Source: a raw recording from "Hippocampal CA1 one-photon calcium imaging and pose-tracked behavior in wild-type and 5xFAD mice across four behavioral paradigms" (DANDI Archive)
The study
A collection of miniscope recordings from dorsal hippocampal CA1 of freely moving mice in open fields and a contextual fear task, made for asking how CA1 cells represent place, movement, objects and context across days, genotypes and treatments.

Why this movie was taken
One recording of many, not chosen for what it shows. Wild-type male H03, 6 months, is in a 44 x 44 cm arena with four fixed objects, day 4 of 4. GCaMP6s (AAV, CAG promoter) brightens as calcium rises in active neurons; imaging is one-photon through a GRIN lens. Left: fluorescence, fixed contrast. Right: local rise above each pixel's 30th percentile in this clip, diffuse background removed, black 0 to white +15.6%; field-wide changes show only on the left. 178 frames, 0-59.43 s, about 0.33 s apart, each averaging 10 raw frames, so fast events are blurred; 2.12 µm per pixel. The clip starts 15 s into the session. The authors motion-corrected the video; bleaching is uncorrected, and compression leaves blocky texture. The animal is not shown. Scored behaviour: speed 0-2 cm/s (2 s means); by the wall 0-8.5 s, then in a corner; rearing 22.3-24.2, 28.1-29.0, 30.9-31.7 s.

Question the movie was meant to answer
Which cells, if any, change in calcium signal during this minute, when and where, and does any change coincide with the scored behaviour?

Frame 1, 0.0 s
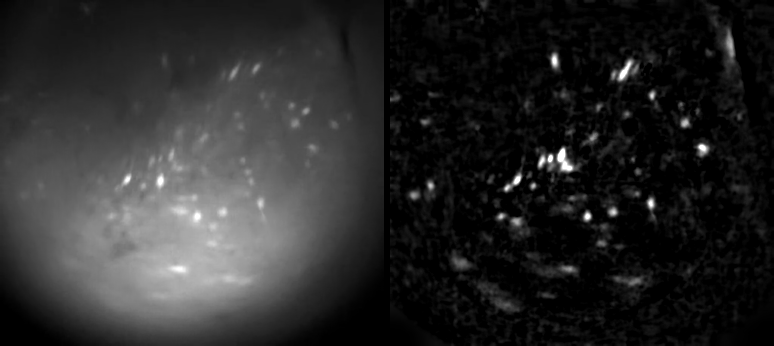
The system is a population of neurons in dorsal CA1, probably mostly pyramidal cells, although the CAG promoter does not restrict GCaMP6s to them. When a cell fires, particularly in a burst, calcium enters through voltage-gated channels and GCaMP6s brightens, then dims over a second or more as calcium is pumped out. A lit cell may therefore have fired moments ago. In other work, CA1 cells fire sparsely, with many tuned to place during movement; in quiet animals, sharp-wave ripples briefly recruit groups of cells. This minute tests whether such activity accompanies a nearly stationary mouse's shift from wall to corner and its rears.

At the start, with the mouse by the wall, a sparse, scattered subset of roughly two dozen cells is above its own low reference. The strongest include a tight group in mid-field, with an elongated pair beside it, and streak-like cells farther off. Many other cells that are bright in raw fluorescence rise only modestly, so resting brightness, which also depends on expression and focus, is not activity. One frame cannot show whether these cells fired together, and early bleaching could inflate some rises. The streak along the dark vessel is probably vessel-edge movement rather than a neuron.

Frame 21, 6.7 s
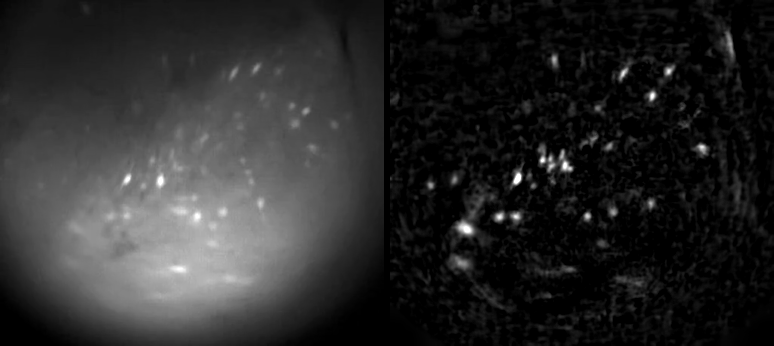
Activity passes between individual cells, then several switch on almost together, although the mouse stays nearly still by the wall. One end of the elongated structure far from the mid-field group holds a high GCaMP6s signal until about 4.7 s and is much dimmer by 5.7 s. Calcium was probably being cleared after its firing slowed or stopped, since a single early burst would have faded sooner. The other end dips but recovers by 6.4 s, so two cells are likely. Members of the mid-field group also fade at different rates, so they are not locked together.

In the sparsely labelled tissue, a thin, tapered structure jumps at 4.4 s and is nearly back to background by 6.4 s, as expected for a brief burst. A cell below the mid-field group fires at 1.3 s and again by 4.4 s.

Between 6.0 and 6.7 s about seven separated spots rise, including a cell near the dark patch with a diffuse extension that could be its dendrites or out-of-focus neighbours, and one beyond the faded elongated structure. Shared input could recruit them, or chance. Fluorescence across the whole field also starts to climb at about 5.7 s. Such selective onsets argue against bleaching or whole-field motion, and they precede the corner period and all rears.

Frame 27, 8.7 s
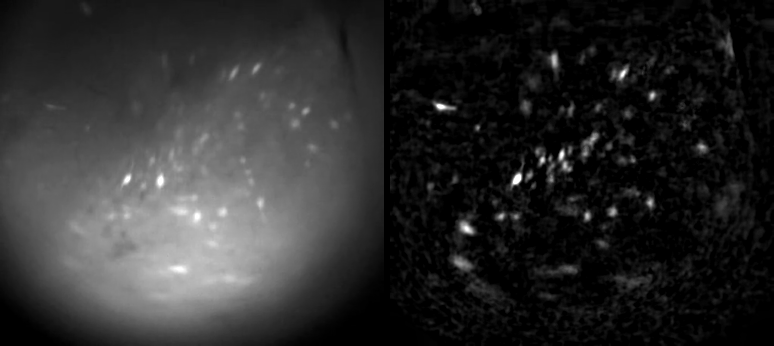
One neuron in the sparsely labelled tissue fires again while others recover and fluorescence rises across the whole field. The thin, tapered structure that fired briefly at 4.4 s is near background at 7.1 s, faint at 7.7 s and bright by 8.1 s, then stays high. It also appears in raw fluorescence, so this is a real GCaMP6s rise, probably from a stronger or longer burst. Its tapered tail suggests a soma with a process, or a dendrite alone; cell type cannot be read from shape.

The cell near the dark patch peaks around 7.1 s and dims, and its diffuse halo is nearly gone by 8.1 s. Faster clearance in thin dendrites could explain this, as could separate out-of-focus cells. Within the mid-field group, one member brightens around 8.1 s while neighbours decline, again showing independent activity.

Beneath these cells, whole-field fluorescence climbs by about 8% from 5.7 to 8.7 s. Summed calcium in neuropil and out-of-focus cells could do this, as could a blood-volume change. The climb and the renewed firing both begin before the wall-to-corner switch at 8.5 s, so entering the corner did not start them.

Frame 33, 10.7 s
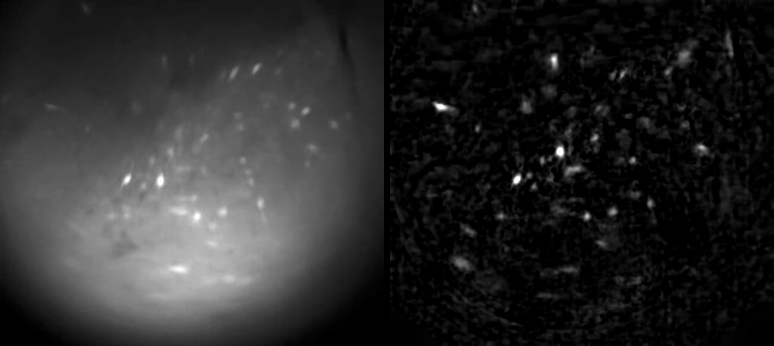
A small set of neurons is recruited about one second after the mouse enters the corner, while most of the earlier set clears its calcium. In the mid-field group, one compact cell jumps between 9.4 and 9.7 s to rival the brightest neuron and stays high through 10.7 s, probably after a burst or continued firing. It lies almost on a modestly active spot, so it could be that same cell firing harder or an overlapping neighbour. A curved structure beside it rises slightly earlier, by 9.4 s, and is already fading, so the two probably belong to different cells. Toward the vessel, a small cell and a diffuse patch also rise around 9.7 s; the cell is fading by 10.4 s.

These onsets fall on the crest of the whole-field rise, which peaks at about 9.4 s, roughly 9% above its level at 5.7 s, and has lost about half of that by 10.7 s. Shared input, perhaps a ripple, could drive both, but averaging hides spike timing and chance remains possible. Because the broad rise began before the switch, it is not a response to the corner. Meanwhile the cell near the dark patch and the elongated cells toward the vessel fade, whereas the sparsely labelled neuron stays bright, so the corner produces no uniform response.

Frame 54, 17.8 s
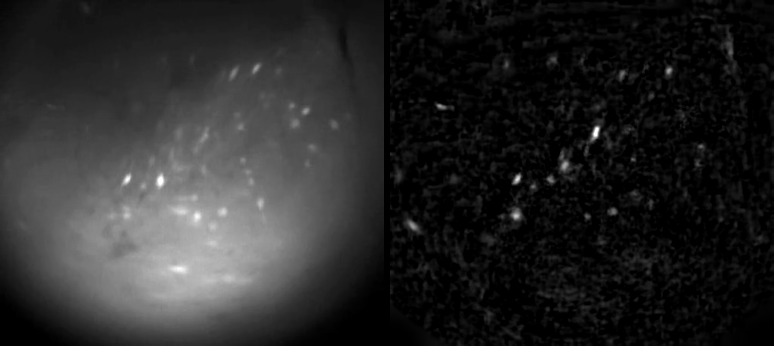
Different neurons take turns being active while the mouse stays nearly still in its corner, so the scored behaviour does not mark these changes. The compact mid-field cell that jumped at 9.7 s fades over several seconds, consistent with calcium clearance after firing stopped. Two cells toward the vessel jump together at about 12.4 s; one is mostly dim by 15.4 s, while the other lasts longer.

Two well-separated cells light up together by 14.1 s, weaken by 16.8 s and recover by 17.8 s. One lies at the tissue's edge; the other, below the mid-field group, had already fired in the first seconds. Shared input could pair them. The sparsely labelled neuron does the opposite, fading by 15.8 s, brightening at 16.5-17.1 s and dimming again. A focus shift is an unlikely cause, because steadily bright cells elsewhere keep the same width and brightness through this seesaw.

On the vessel side of the mid-field group, one small spot is strong by 16.1 s, then an elongated neighbour dominates from 17.5 s. They are probably separate cells, though parts of one neuron remain possible.

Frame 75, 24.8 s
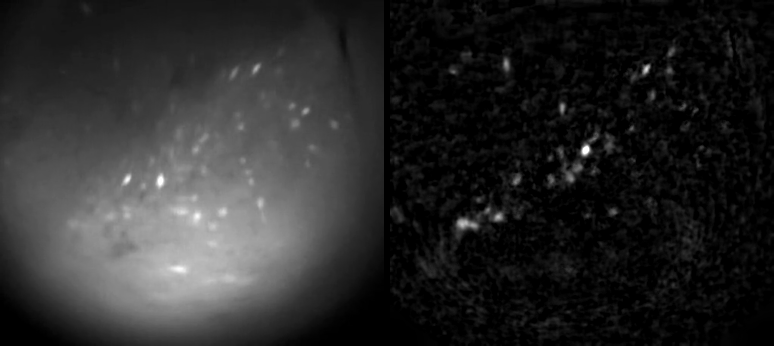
Activity thins out across the population before the first rear (22.3-24.2 s), then several separated neurons fire almost together as it ends. On the vessel side of the mid-field group, the elongated cell and a compact neighbour are both bright at 18.8 s. By 20.1 s the elongated cell has faded but its neighbour persists, which favours separate neurons, while another group member becomes strong.

Most of these cells are clearing calcium by 21.5 s, when a compact neuron near the dark patch is already bright. It peaks around 22.5 s and dims by 23.5 s. Its onset, at about 21.2 s, precedes the rear, so rearing did not trigger it, although preparatory activity remains possible. Whole-field fluorescence rises by about 6% just after the rear begins, from 22.2 to 22.8 s, then partly falls.

Between 24.2 and 24.8 s at least six separated spots rise, including the compact mid-field neighbour, cells beside and beyond the dark patch, and scattered cells in the sparsely labelled tissue. Shared post-rear input, perhaps a ripple, could recruit them, but one rear cannot exclude chance.

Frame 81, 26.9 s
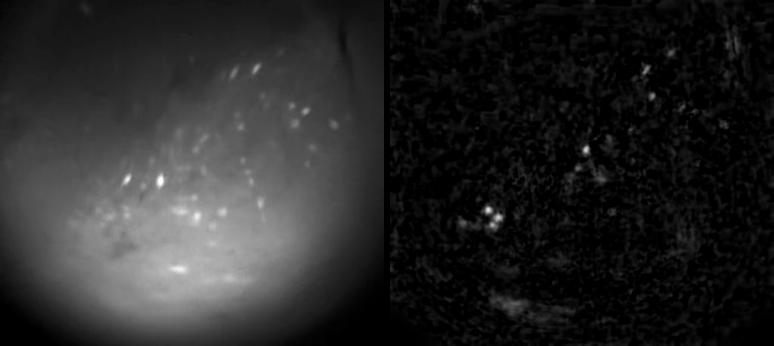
Three neighbouring neurons beside the dark patch become active in turn between the first and second rears, while most of the cells active just after the first rear clear their calcium. One member, already moderately bright at 24.8 s, strengthens by 25.5 s, as a cell beside it appears. The third is the neuron that fired just before the first rear; it is dim by 25.9 s and jumps again by 26.5 s. Separate peaks and onsets argue against light spreading from one cell. Shared input is possible, but a recent study of freely moving mice found that neighbouring CA1 place cells are no more similar in tuning than distant ones [PMC12933062], so chance clustering remains plausible.

The compact mid-field cell fades slowly, as do the pair beyond the dark patch and the sparsely labelled cells. A cell toward the vessel rises by 25.5 s and later weakens, and a diffuse structure beside the compact cell rises briefly around 26.2 s. The broad patch at the tissue's lower edge is probably out-of-focus cells or neuropil.

No scored rear occurs here, so these onsets are not tied to rearing itself.

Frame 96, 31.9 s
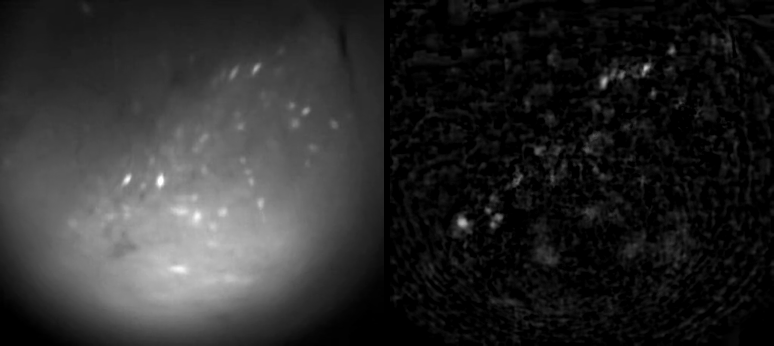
Around the second rear (28.1-29.0 s), activity shifts away from the cells near the dark patch and mid-field, then returns to much the same set. The trio dims through 28.5 s and the compact mid-field cell is weak, while elongated neighbours toward the vessel brighten; these are weaker by 30.2 s. By then the compact cell and two of the trio are strong again, probably after renewed firing. This recurrence could reflect shared input, perhaps repeated ripples. Steadily bright cells keep their width, so a focus shift is an unlikely cause.

One further neuron beside the trio, active at 24.8 s but faint at 26.9 s, is bright again by 30.2 s and strongest at 31.9 s, while the trio dims. Its onset precedes the third rear (30.9-31.7 s), so that rear did not start it.

With the third rear, fluorescence rises across the whole field, by about 10% between 30.6 and 31.9 s, a larger change than with either earlier rear. Many out-of-focus cells and neuropil becoming active together could produce it, as could a blood-volume change. Just after the rear, the vessel-side cells rise again, with a different neighbour strongest. A link to rearing is suggestive only.

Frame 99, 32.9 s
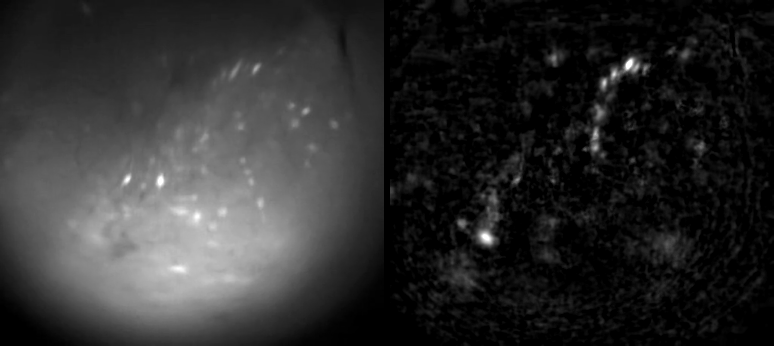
Within about a second of the third rear ending (31.7 s), a chain of structures along an arc from the vessel-side group toward mid-field becomes active, while fluorescence keeps climbing across the field. The arc's lower parts are almost absent at 31.9 s, emerge by 32.2 s and are clear by 32.6 s, while one compact cell near the vessel end jumps only at 32.9 s and also appears in raw fluorescence. Such staggered rises suggest several neurons sharing input, perhaps a ripple, rather than one cell, although the lower elongated stretch could be a dendrite. The background is now about 15% above its level just before the rear, which suggests that many cells and processes out of focus are also active, though a blood-volume change could contribute.

Near the dark patch, the neuron that peaked at 31.9 s clears its calcium as another appears by 32.6 s and is very bright by 32.9 s. It has a diffuse extension like the cell at 6.7 s, but it lies about 40 µm away from that cell, so it is a different neuron.

All three rears have now been followed by renewed activity, but in partly different cells, so a link to rearing remains suggestive.

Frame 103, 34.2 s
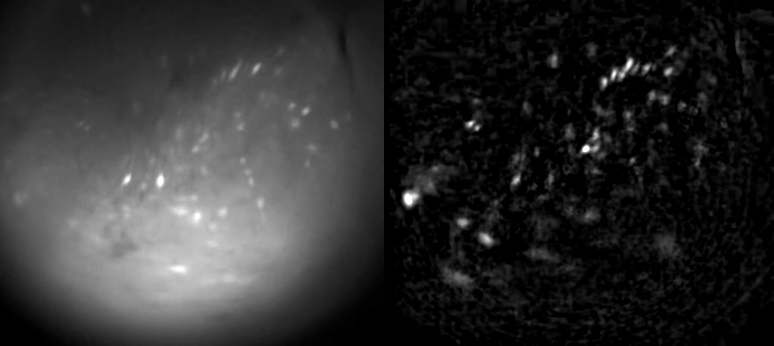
Two to three seconds after the third rear, whole-field fluorescence reaches a first peak and new neurons join, while the arc's lower stretch clears its calcium. The background at 34.2 s is about 18% above its level at 30.6 s. The recurrent compact mid-field cell, at the lower end of the arc, jumps at 33.2 s and stays bright. By 34.2 s the vessel end stands out as a row of separate spots, which supports several neurons rather than one cell.

At the tissue edge beyond the dark patch, a cell faint at 33.6 s is among the strongest by 33.9 s, and is visible in raw fluorescence by 34.2 s, probably after a burst. Its diffuse surround begins rising by 33.2 s, before the soma, which suggests out-of-focus cells or neuropil as well as its own dendrites. In the sparsely labelled tissue, one small cell appears at 33.2 s and an immediate neighbour by 33.9 s.

The neuron near the dark patch dims gradually as its extension fades almost completely. In-focus cells start at different moments over about two seconds, but they do so during one broad rise, so a shared drive lasting seconds fits better than either a single synchronous volley or unrelated firing.

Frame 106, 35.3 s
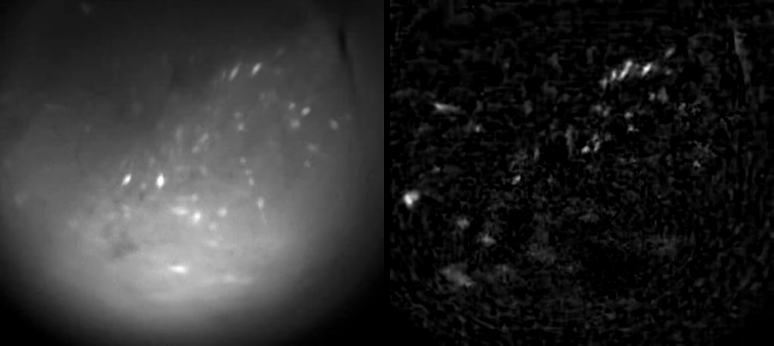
Most neurons active after the third rear now clear their calcium, and whole-field fluorescence falls with them, while two structures rise against that trend. The background loses about half of its post-rear gain between 34.2 and 35.3 s. The compact mid-field cell holds through 34.6 s and is much weaker by 35.3 s, and the neurons near the dark patch dim more gradually. At the tissue edge, the diffuse surround is largely gone by 34.9 s while the cell stays bright. Its earlier rise and earlier loss fit separate out-of-focus cells or neuropil, although faster clearance from thin dendrites remains possible.

In the sparsely labelled tissue, one member of the small pair fades before its neighbour, so they are probably two cells. Near them, a tapered structure emerges at 34.9 s and is clear by 35.3 s, in the same place as the one that fired around 5 and 8 s. In the vessel-side row, one cell strengthens from 34.2 to 34.9 s while its neighbours hold or weaken, supporting independent firing.

Steadily bright cells keep their shape, so the shared dimming is more likely a fall in activity, or in blood-related background, than a focus shift. No rear accompanies these changes.

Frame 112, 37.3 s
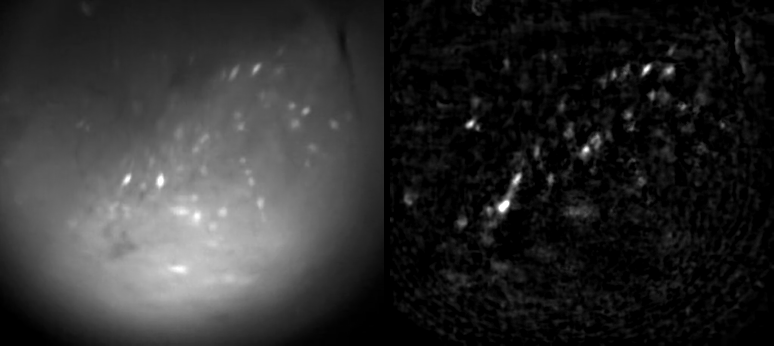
Fresh firing replaces fading activity about four to five seconds after the third rear, and a second, steeper whole-field rise begins. The background reaches its low at about 35.9 s and is about 8% higher by 37.3 s, with no rear scored. The compact mid-field cell, weak at 35.3 s, fires again by 35.9 s and is dimming by 37.3 s. Near the dark patch, a soma-like spot and a long extension toward mid-field appear together between 36.3 and 36.6 s. A burst whose spikes also invaded a dendrite could explain this. However, the far end coincides with a cell bright in raw fluorescence, so two cells may be active. The surrounding haze fades by 37.3 s while both bright points persist.

In the sparsely labelled tissue, one of the small pair that fired around 34 s emerges again at 36.6 s and is bright by 36.9 s, as the tapered structure clears its calcium. The tissue-edge cell and most of the vessel-side row also fade, but one row member holds and a neighbour rises by 37.3 s.

At least eight separated spots start between 36.3 and 37.3 s, so shared input, perhaps one or more ripples, is plausible.

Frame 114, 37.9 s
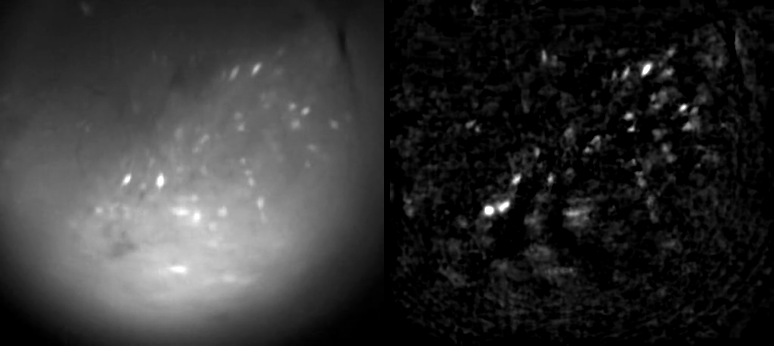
The whole field reaches its brightest moment of the movie so far about six seconds after the third rear, as a neuron beside the dark patch fires strongly. The background at 37.9 s is about 23% above its level just before that rear, and follows the labelled tissue. Many out-of-focus cells and much neuropil active together could explain this; a blood-volume change is also possible. No scored rear accompanies it, so rearing is not needed for such a rise.

The neuron beside the dark patch is only modestly raised at 37.3 s, bright by 37.6 s and stands out in raw fluorescence at 37.9 s, probably after a burst. It is the member of the earlier trio that also fired just before the first rear. Its neighbour, active since 36.6 s, weakens only slightly, which confirms two cells.

The link from that neighbour toward mid-field fades almost completely while both its ends persist. This favours two cells under shared haze, although faster clearance from a thin dendrite remains possible.

The compact mid-field cell and the one in the sparsely labelled tissue keep clearing calcium. Several small cells between mid-field and the vessel rise by 37.6 s, some weakly enough to be uneven background.

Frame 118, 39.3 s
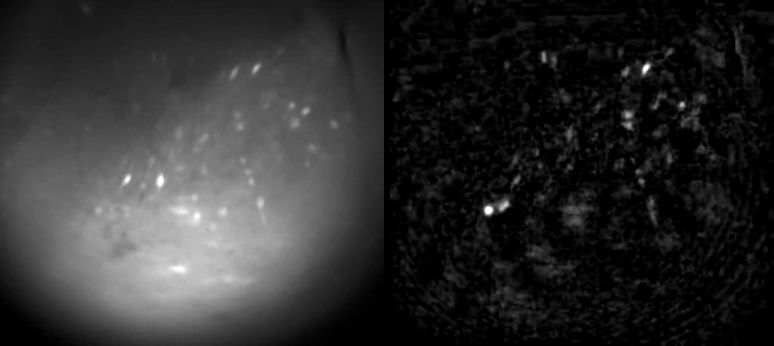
The broad activity begins to subside while a few neurons stay active, with no rear scored. Whole-field fluorescence falls by about 6% from 37.9 to 39.3 s, and most in-focus cells dim with it. The neuron beside the dark patch stays near the display's upper limit through 39.3 s, but its raw signal is already falling slowly, consistent with slow GCaMP6s decay after a strong burst. Its neighbour dims gradually as well. The cell at the far end of the former link loses over half of its rise by 39.3 s, faster than the near end, so the two ends decay at different rates. This adds support for two cells rather than one neuron with a dendrite.

The strong vessel-side row member persists as its neighbours weaken. Between mid-field and the vessel, one small cell holds while the one beside it fades by 38.3 s and rises again by 39.3 s, probably through renewed firing. A tapered cell farther below rises modestly by 39.3 s. These differences argue against focus or bleaching as the cause.

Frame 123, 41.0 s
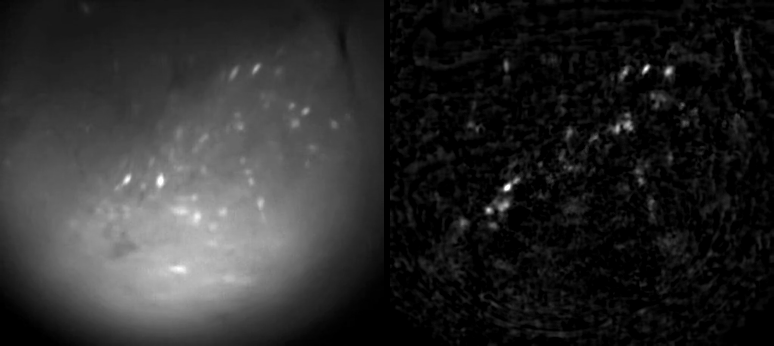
A neuron on the mid-field side of the dark-patch cells fires as the strongest one there clears its calcium. It is probably a member of the elongated pair that was active when the clip began. It is near background at 40.0 s, clear by 40.3 s and brightest at 40.6 s, when raw fluorescence also shows it, probably after a burst. A fainter spot rises with it, possibly its process or the adjacent resting-bright cell. The neuron that was near the display limit at 39.3 s dims steadily through 41.0 s, consistent with slow GCaMP6s decay after firing eased. Two weaker spots appear beside this cluster at 40.6 s.

Between mid-field and the vessel, one cell strengthens by 39.6 s and a neighbour joins by 40.0 s. In the vessel-side row, one member rises by 40.3 s and another jumps only at 41.0 s, while the established one persists. Small spots in the sparsely labelled tissue rise around 40.0 s.

Several of these onsets fall between 40.0 and 40.6 s, so shared input is possible, but others start earlier or later. Meanwhile whole-field fluorescence and the diffuse lower-tissue signal keep falling, so these rises are selective. No rear is scored.

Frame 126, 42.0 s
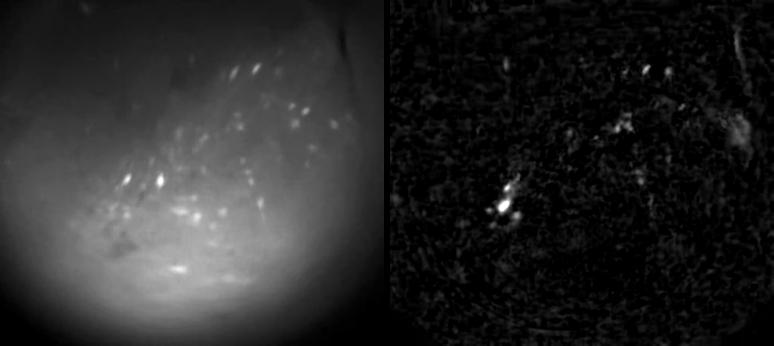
A neuron beside the dark patch fires strongly while most of the population clears its calcium. Its spot, still moderately raised at 41.0 s, weakens slightly at 41.3 s, strengthens by 41.6 s and is the brightest in the field by 42.0 s, when raw fluorescence also shows it. This reversal points to a fresh burst rather than slow decay, probably in a cell of the earlier active pair. A smaller neighbour becomes clear only at 42.0 s, perhaps a separate cell or a process of the bursting one. The cell that peaked at 40.6 s dims, as do spots on the other side, so the cluster is not rising together.

The vessel-side row declines unevenly: one member is nearly gone by 42.0 s while the established one lasts best. Beside the vessel, a broad haze emerges at 41.6 s and grows. It could be neuropil or out-of-focus cells, but the vessel edge brightens slightly too, so local tissue movement or blood-flow change is also plausible. No scored rear accompanies these changes.

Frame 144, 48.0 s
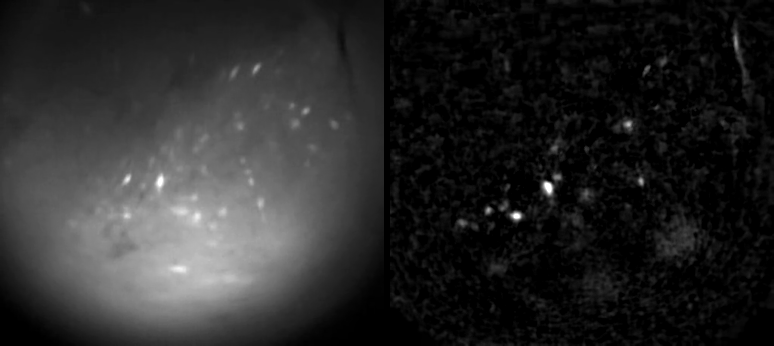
Activity passes from neuron to neuron beside the dark patch, then spreads to mid-field at the end, with no rear scored. The cell that dominated at 42.0 s clears its calcium as the weak adjacent spot becomes very bright by 42.3 s. This opposite course shows that they are separate neurons. The second cell is the one below the mid-field group that fired in the first seconds and around 14 s. It stays near the display limit through 48.0 s, but its raw signal peaks by about 43.6 s and then falls slowly, by roughly a third by 47.7 s. That decline is slow for one brief burst, so firing probably continued at a lower rate. A curved extension beside it is gone by 46.0 s, perhaps a dendrite clearing faster or another cell.

On the cluster's other side, the recurrent trio member jumps by 45.0 s and dims by 47.0 s, when one farther out has risen.

Between 47.3 and 48.0 s a different mid-field neuron fires, next to the brightest resting cell and more than 100 µm from the recurrent compact one; raw fluorescence also shows it. Several weaker cells toward the vessel rise with it, so shared input, perhaps a ripple, is possible. The broad lower-tissue haze that emerges by 45.0 s and persists looks more like neuropil or out-of-focus cells, while the vessel-side haze fades.

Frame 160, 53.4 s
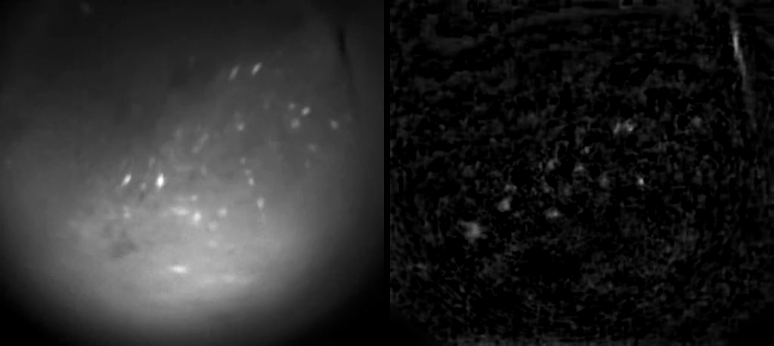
Activity spreads through a succession of neurons from the dark patch toward the vessel, then nearly dies away, with no rear scored. By 49.0 s the trio member beside the long-active cell is very bright again, while the long-active cell dims steadily and is nearly at background by 53 s, consistent with calcium clearance after firing eased. Between mid-field and the vessel, a cell jumps by 48.3-49.0 s beside one already raised, so the two are probably separate neurons.

The mid-field neuron that fired at 48.0 s weakens between 49.7 and 50.7 s as small neighbours beyond it brighten. These fade by 51.7 s, when the recurrent compact mid-field cell fires again, with a cell beside the dark patch and others nearby starting at 51.4-51.7 s. Such staggered onsets over about three seconds fit sequential recruitment better than one ripple.

By 53.4 s nearly all these cells, the lower-tissue haze and whole-field fluorescence have dropped together, the last by about 9% from 50.7 s. Steadily bright cells keep their width and nearly all their brightness, so waning firing, or a fall in blood-related background, explains this better than a focus shift.

